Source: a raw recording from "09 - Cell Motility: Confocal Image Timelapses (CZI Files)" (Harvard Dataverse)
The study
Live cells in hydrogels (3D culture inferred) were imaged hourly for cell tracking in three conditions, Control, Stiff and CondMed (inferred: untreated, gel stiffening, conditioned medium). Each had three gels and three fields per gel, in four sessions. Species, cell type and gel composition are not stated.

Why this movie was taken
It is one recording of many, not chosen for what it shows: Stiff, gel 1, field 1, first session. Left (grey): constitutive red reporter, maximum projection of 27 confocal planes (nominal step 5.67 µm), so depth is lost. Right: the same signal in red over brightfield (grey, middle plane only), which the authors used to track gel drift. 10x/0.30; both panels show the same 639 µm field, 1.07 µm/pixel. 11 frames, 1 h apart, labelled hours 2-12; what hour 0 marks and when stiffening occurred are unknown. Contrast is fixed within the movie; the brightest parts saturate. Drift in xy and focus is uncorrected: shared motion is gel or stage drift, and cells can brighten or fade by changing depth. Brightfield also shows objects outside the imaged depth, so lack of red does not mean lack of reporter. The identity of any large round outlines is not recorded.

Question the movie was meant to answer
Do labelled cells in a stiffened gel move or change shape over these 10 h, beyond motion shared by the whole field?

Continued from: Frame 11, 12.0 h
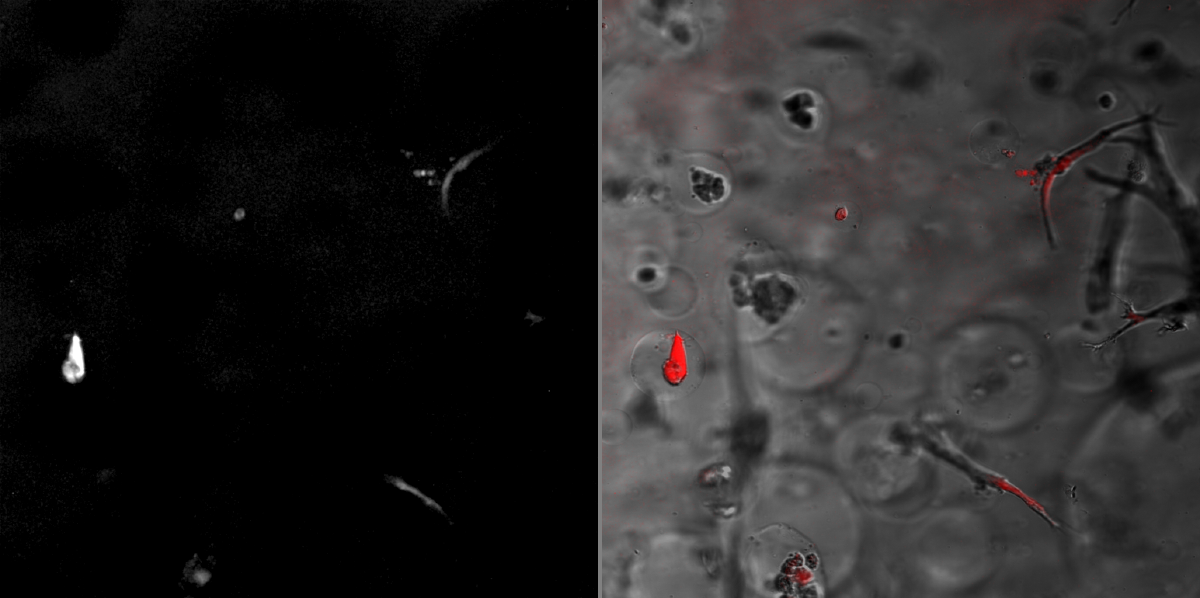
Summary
The spread cells are probably mesenchymal-like cells in a hydrogel. In other synthetic gels, dermal fibroblasts take elongated, multipolar shapes with adhesion proteins at their protrusion tips [PMC3857815], and cells must cut crosslinks to make room for spreading [PMC9036035]. Here the forked, spindle and branched cells already had long processes at 2 h and kept their brightfield outlines to 12 h, while the field drifted by tens of micrometres. The sampled depth also moved steadily one way. Reporter left the long spindle and filled the arch, then faded there too, and the stretch of the small branched cell showing reporter slid about 100 µm from its ragged end into its tail without the cell moving.

The clearest activity came from one cell inside a round outline. Its refractile body tilted from 5 h and stood upright with a stalk at 6 h. It showed beaded tips at 7 h, redirected into an upright process and side arm at 8 h, and leaned away from a stretched arm at 9 h. It became a teardrop at 10 h, split its tip into a T at 11 h, and thickened its neck at 12 h. Its body shifted one way and then back within the outline, and its base held still from 9 h, consistent with probing and contraction in a confined space. The compact granular bodies formed no processes and may be dying or dead.

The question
The movie answers this partly. No labelled cell travels convincingly beyond the shared drift: the arch, short cell and compact bodies keep their relative places throughout. One cell changes shape and moves its body by perhaps 10-15 µm within its outline. The best evidence is at 7-12 h, when it is sharpest. Depth changed in one direction only, so it cannot easily explain a body that shifts and returns, though thin arms could still leave the sampled depth. Most other gains and losses of reporter match the focus drift, and slow movement in depth is hidden by projection. In two control fields of the same dataset, labelled cells also stay within about 6 µm of their places over 10 h once drift is removed. Lack of travel here therefore cannot be credited to stiffening, and the time of stiffening is unknown.

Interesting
First, the active cell's arms formed and faded close to a round outline. It may be probing a cavity wall or other interface. I am fairly confident of reshaping, but not of adhesion; the straight thread at 9 h, with its tip nearly fixed as the body moved away, is the best hint of it. Faster 3D imaging with actin and paxillin labels, plus a dye marking gel polymer, would test this.

Second, the spread cells look static at hourly sampling. Reporter advanced along the small branched cell's tail, but brightfield shows its end in nearly the same place from 6 to 12 h, so it was probably not extending. These cells may be firmly anchored, trapped by the network or simply slow. Confidence in little travel is high, in its cause low. Drift-corrected stacks with embedded beads, and a protease inhibitor or local gel softening, would separate these.

Third, the row of spots beside the forked cell's junction and the lobed compact bodies could be remains of dead cells. They were already visible in brightfield early on and kept their places, so the movie shows no fragmentation in progress. Confidence in death is low; a membrane label, viability dye and caspase reporter would help.

